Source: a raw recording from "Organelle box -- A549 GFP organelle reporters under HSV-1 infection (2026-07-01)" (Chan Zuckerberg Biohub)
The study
Live A549 human lung adenocarcinoma cells, each well carrying one GFP-tagged organelle marker, are filmed uninfected or infected with mCherry-tagged herpes simplex virus 1 at MOI 3. The collection covers six markers; for this one there are 9 uninfected fields (well A6) and 16 infected fields (well B6). Fields of one well may overlap and are not independent replicates.

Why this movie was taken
It is one uninfected control field from well A6, for comparison with infected well B6. Four panels show the same field. Top left: GFP-tagged CLTA, a marker for clathrin-coated vesicles, as a maximum projection that may not span the whole cell depth. Top right: label-free phase, one plane. Bottom left: the virus's mCherry channel, one plane; no virus was added here. Bottom right: Hoechst (DNA), one plane. Spinning-disk confocal, 0.351 µm per pixel. There are only 7 frames, at 0, 3, 6, 9, 12, 15 and 18 h after virus was added to the infected wells, so cells can move, divide or detach unseen between frames. Contrast is fixed, with gamma 0.7 for fluorescence; the brightest parts can saturate. Bleaching, drift and focus are not corrected. Nobody chose this field for what it shows, and it may be uneventful.

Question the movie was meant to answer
Without virus, how do the CLTA signal, cell shape, cell cover and nuclei look over 18 h, and what, if anything, changes?

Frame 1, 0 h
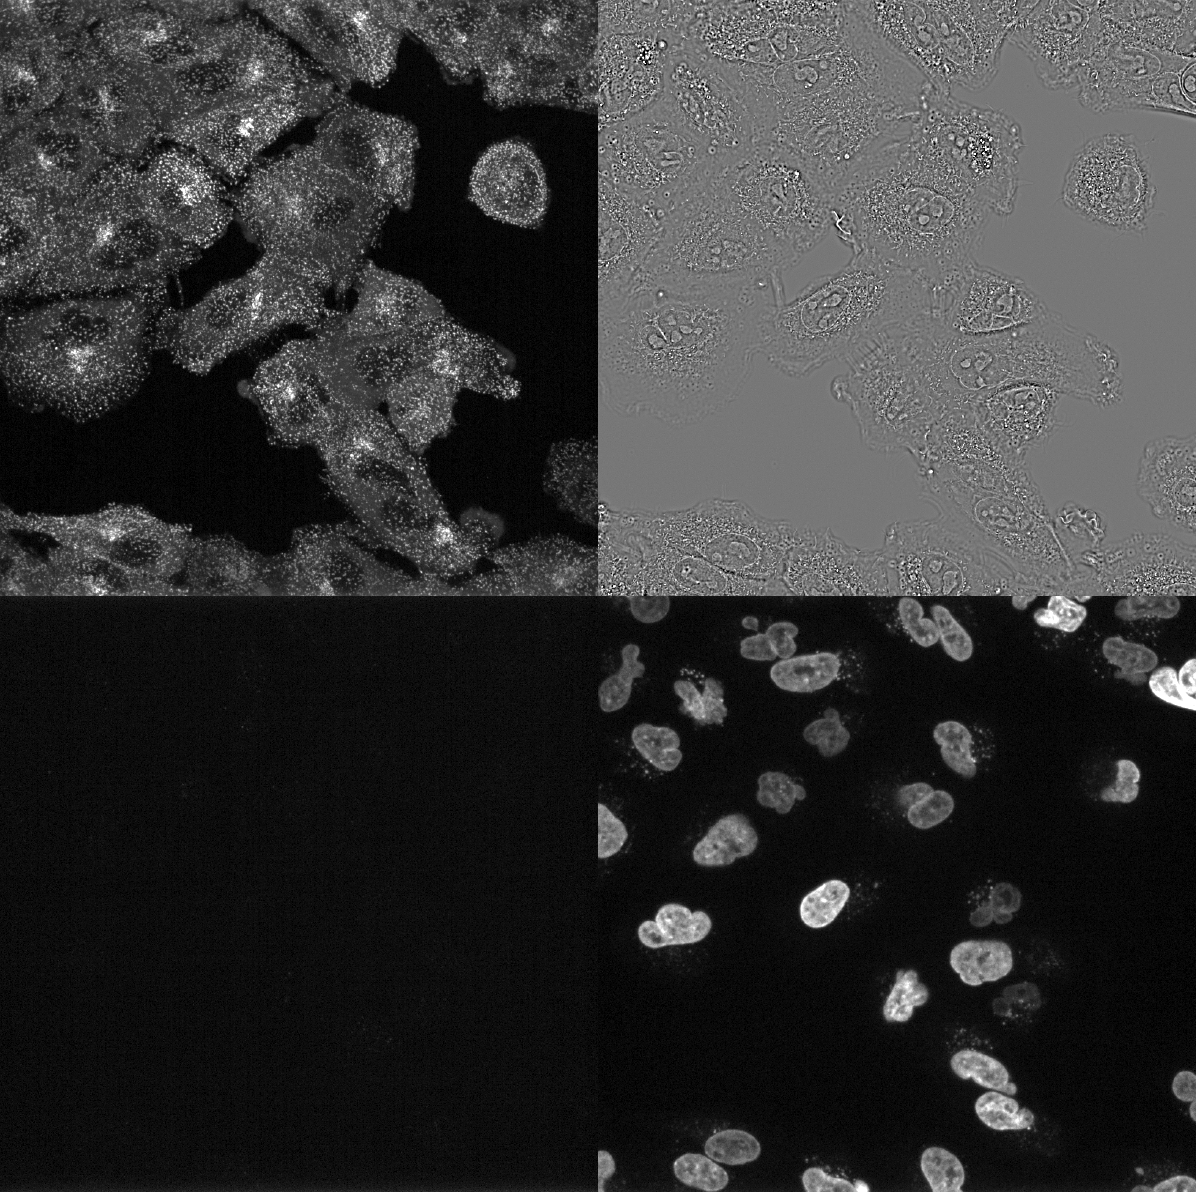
These A549 lung carcinoma cells use clathrin to bud cargo-carrying vesicles from the plasma membrane and from the trans-Golgi network (TGN) and endosomes. Tagged CLTA, a clathrin light chain, reports both pools: scattered puncta across each cell, probably mostly coated pits and vesicles, and a dense patch beside many nuclei, where the TGN and recycling endosomes normally gather. The projection cannot separate surface puncta from deeper ones. Because HSV-1 in other work remodels these membranes and takes its envelope from them, this field sets the uninfected baseline, and the mCherry channel is accordingly empty.

At 0 h the cells are mostly well spread and attached, forming a cohesive sheet with thin lamellar edges beside bare substrate they could still fill. One isolated cell is compact, and a small rounded body near the lower sheet shows no clear nucleus in this plane, so it may be a fragment or a poorly attached cell.

Phase shows nucleoli, and no nucleus has obvious mitotic chromosomes. Yet many nuclei are lobed or cleft, some apparently with micronuclei, so irregular nuclei exist here without virus; past mitotic errors are one possible cause. Hoechst specks cluster beside several nuclei, perhaps dye in lysosomes, though mitochondrial DNA is possible.

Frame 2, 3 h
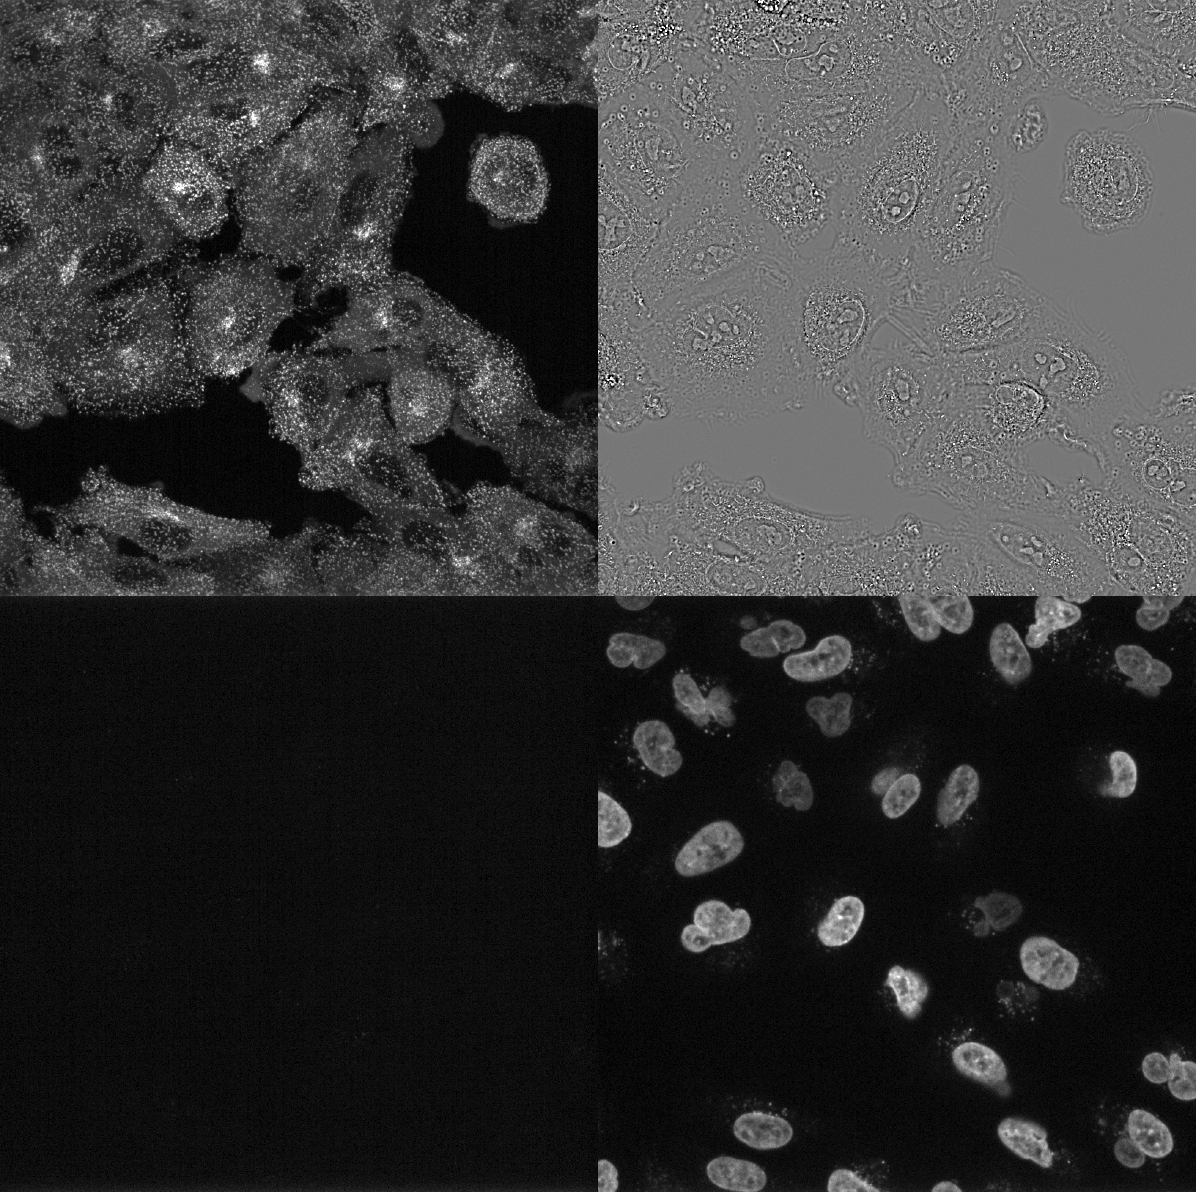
The sheet is spreading and rearranging as cells crawl, as expected of migratory epithelial cells facing free substrate; bare area falls from about 31 to 20% of the field. The large cell at the left margin has shifted, nucleus included, against its neighbour, nearly closing the gap between them. Cells at the lower right have come in from the edge and now bridge to the central group, probably by actin-driven lamellipodia. The isolated cell stays compact and in place. The small lower body is no longer distinct, and another small rounded body, without a visible nucleus in this plane, has appeared by the upper sheet edge, perhaps a bleb or retraction remnant.

CLTA keeps both puncta and juxtanuclear patches as cells move, so trafficking membranes stay organised, though turnover cannot be followed at this interval. Some lobed or kinked nuclei now look smoother, so past mitotic errors may not be the whole explanation: cell forces may deform them reversibly, or the optical plane may have shifted. No mitotic figures are evident, and mCherry remains empty.

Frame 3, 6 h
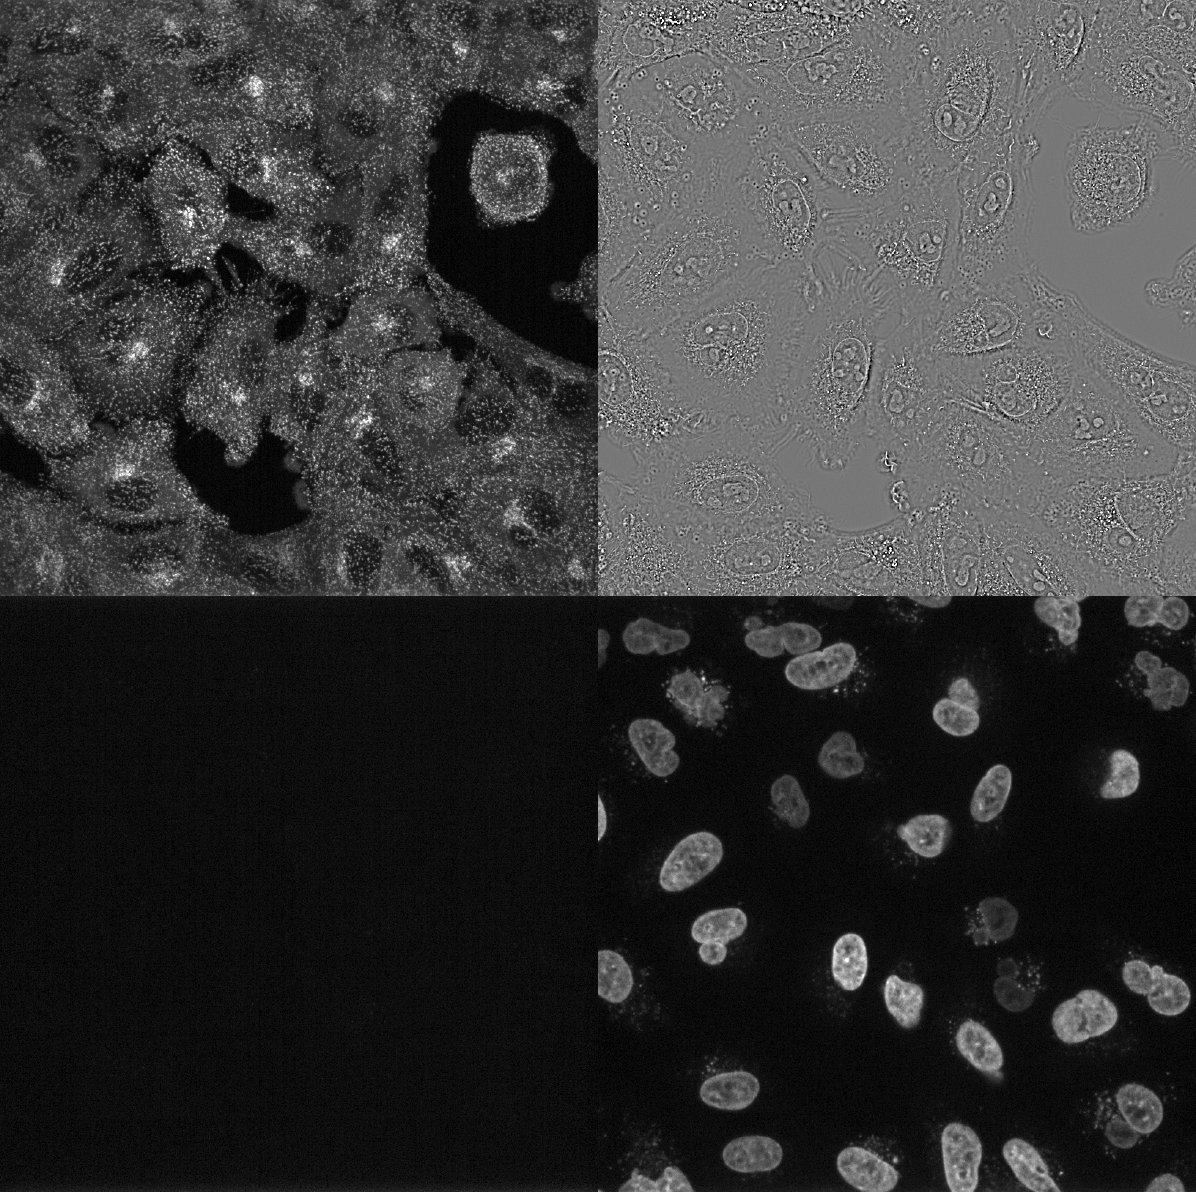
The sheet is closing its open space by collective spreading. The band of bare substrate that separated the upper and lower cells at 3 h is now bridged on its left side, as a lower cell and its nucleus have moved up to the cells above, leaving a smaller pocket into which neighbours extend lobes. Cells bordering the right-hand gap now share a smooth, concave edge, probably held under tension by an actin cable. The central sheet pays a local price: small openings with thin retraction fibres suggest cells pulling apart faster than they fill in. The isolated cell remains compact, and a second, blebby cell edge has appeared at the right margin.

CLTA still marks puncta and juxtanuclear patches in most cells, so clathrin traffic keeps its layout during this movement. One trilobed nucleus now reads as an oval with a small round satellite, probably a micronucleus or a lobe joined outside this plane. No mitotic figures are evident, and mCherry stays empty.

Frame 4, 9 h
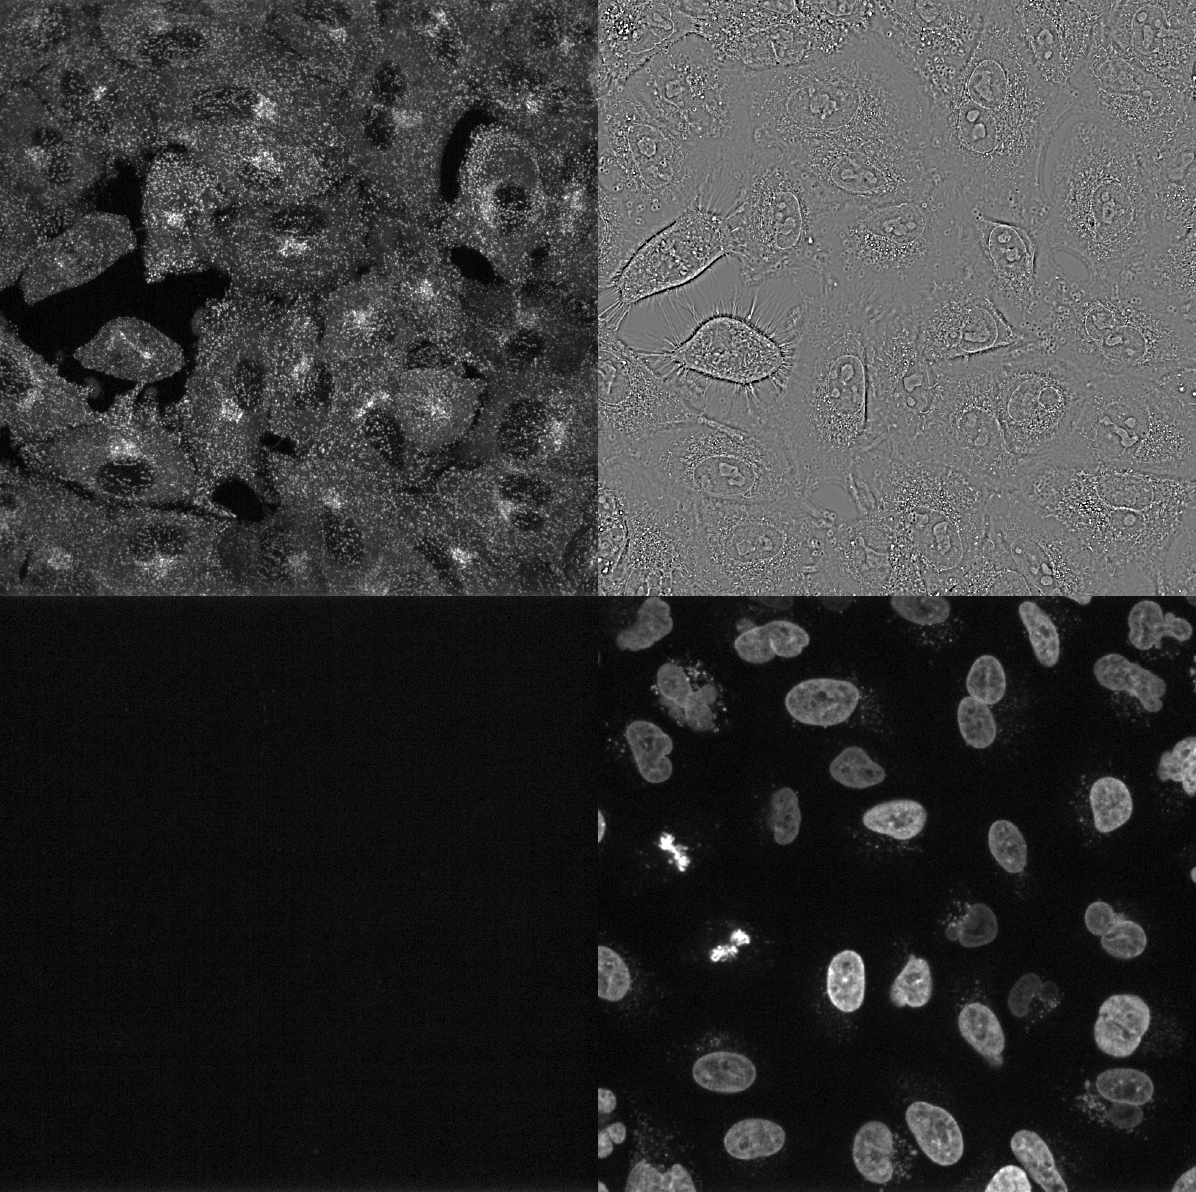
Two neighbouring cells in the left part of the sheet have probably entered mitosis. Their oval nuclei, one with the round satellite, are now small, irregular, very bright Hoechst clumps, consistent with prometaphase or metaphase chromosomes. Both cells have contracted and thickened, leaving bare substrate and many retraction fibres that mark their former spread. They are not fully round, and their uneven chromatin could instead mean faulty alignment or early death; clear blebbing or fragmentation is absent, and the next frame should help decide.

CLTA supports division. The upper cell has lost a distinct juxtanuclear patch, as when the Golgi disperses in mitosis, keeping one weak focus beside its chromatin. The lower cell carries two foci on opposite sides of its chromatin, about 11 µm apart, where spindle poles would lie. These could be clathrin on the spindle, where tagged CLTA sits in mitotic HeLa cells [PMC7875487], or membrane gathered at the poles.

Elsewhere spreading wins. The formerly compact isolated cell has flattened and nearly joined the sheet, so it was viable; its notched nucleus is rounder. The right gap is now a crescent and small openings, and the lower pocket has almost closed. mCherry stays empty.

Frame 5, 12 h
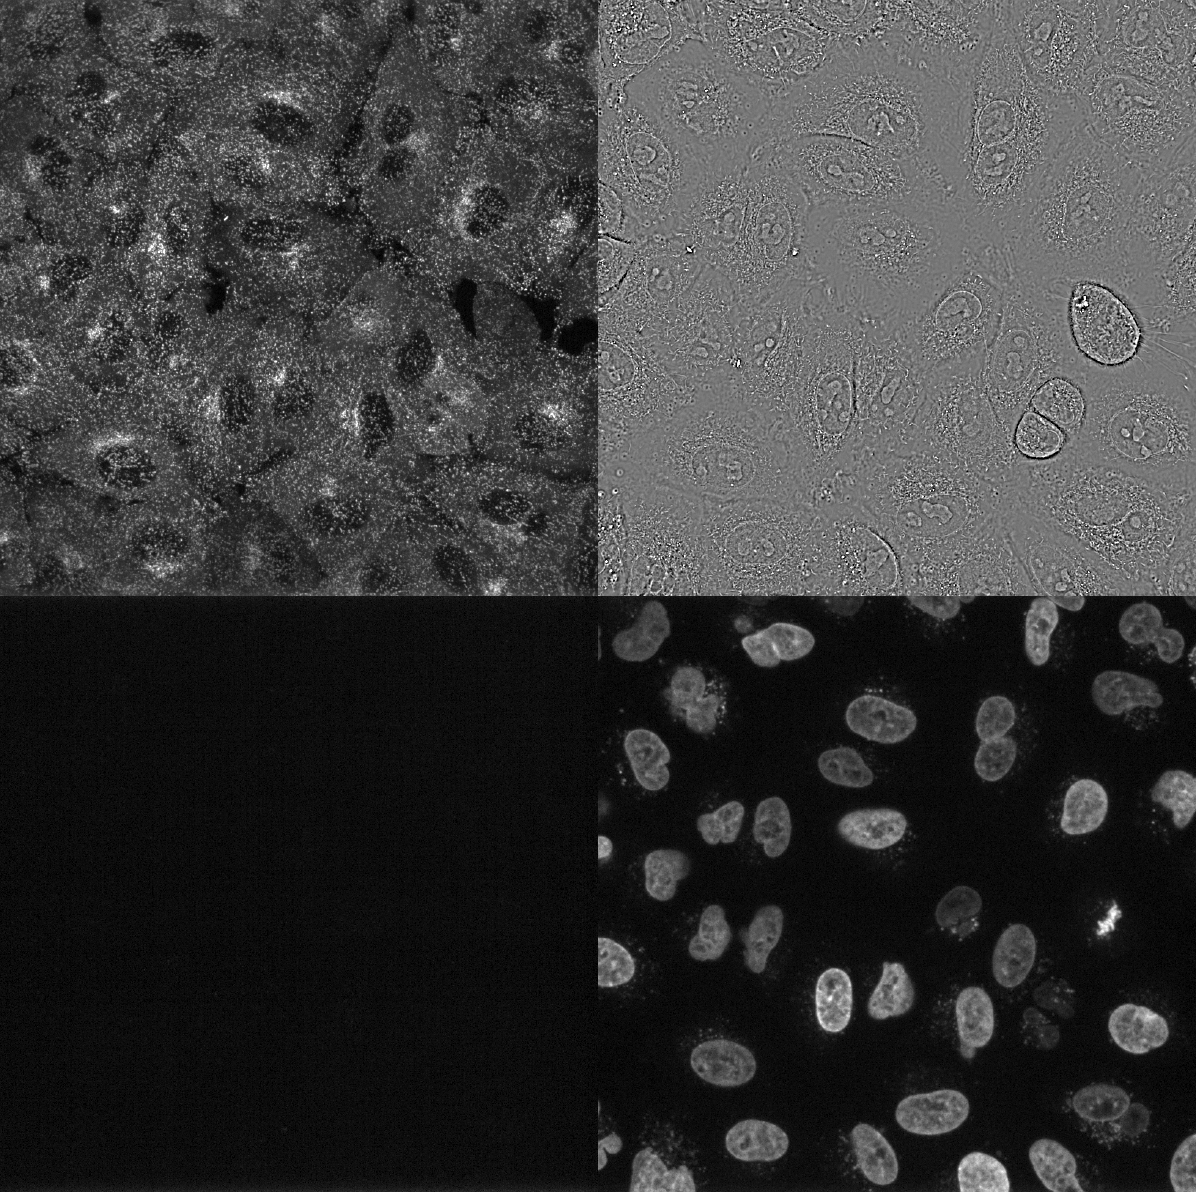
Both mitotic cells have probably completed division, so faulty arrest or early death now looks unlikely. Their two chromatin clumps are gone, and four small interphase nuclei lie in the same area, while the daughters have respread and, with their neighbours, closed the large left gap. CLTA clusters beside at least some of these nuclei suggest that the TGN and endosomes have regathered. Several daughter nuclei are already lobed, so irregular shape can arise as the nucleus reforms after mitosis, although incomplete re-expansion may contribute.

Division continues on the right. A cell with a bilobed nucleus has rounded up around a ragged bright plate, probably prometaphase or metaphase. It has lost any clear CLTA patch and opened gaps beside itself as its edges retract. Below it, two compact cells abut along a sharp boundary where one dim-nucleus cell lay, probably daughters late in cytokinesis. Their nuclei remain dim, perhaps from low Hoechst retention or focus.

mCherry stays empty, so this rounding occurs without virus.

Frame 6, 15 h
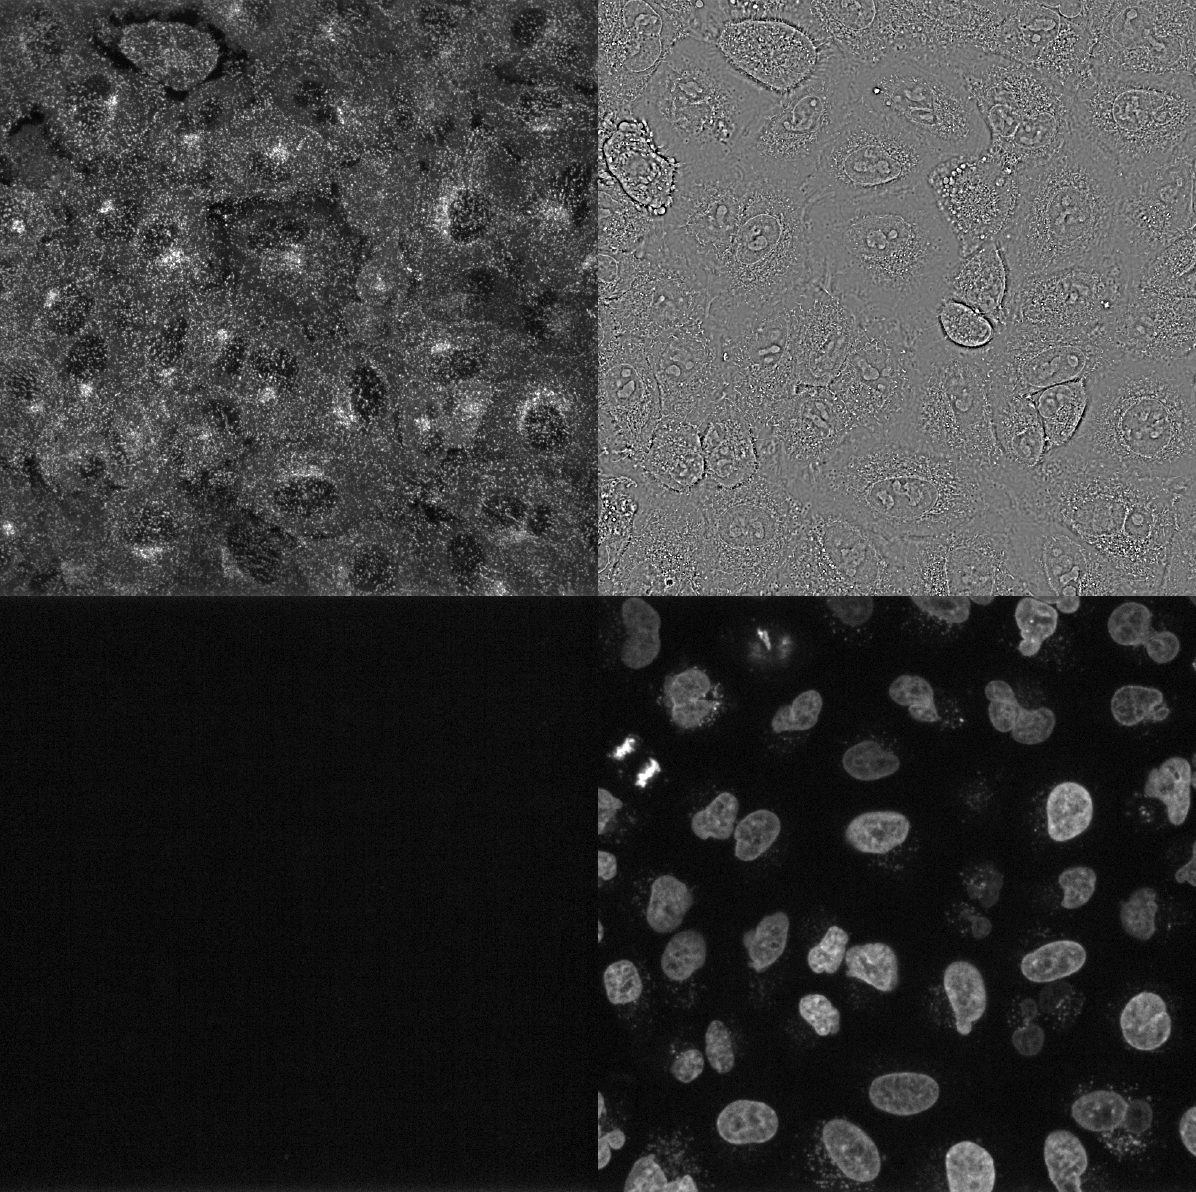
Proliferation now dominates in this nearly closed sheet, with less than 1% of the field bare. The right-hand mitotic cell has divided into two flat daughters with small nuclei, and their respreading has sealed its gaps. At the left edge, a cell with a notched nucleus at 12 h is in anaphase, its two parallel chromosome sets separating inside a ruffled, blebby outline. Near the top, a cell with a cleft nucleus, accompanied by a small satellite since 0 h, has rounded up around a thin metaphase plate; blurred Hoechst signal on both sides may be misaligned chromosomes, the satellite or chromatin outside this plane.

Paired smaller nuclei replace single ones at the lower left, lower centre and probably upper centre, so whole divisions fit between frames. CLTA forms compact patches beside many interphase nuclei, but the metaphase cell has only dispersed puncta, consistent with Golgi dispersal.

The other dim-nucleus cell has probably divided too, into two compact cells. Dimness persists across division beside sharply focused neighbours, favouring poor Hoechst retention, perhaps by dye efflux, over focus alone. Next to this pair, a vacuolated body holds Hoechst specks but shows no nucleus; it may be an anucleate fragment, or its nucleus may be too dim or outside this plane. mCherry stays empty.

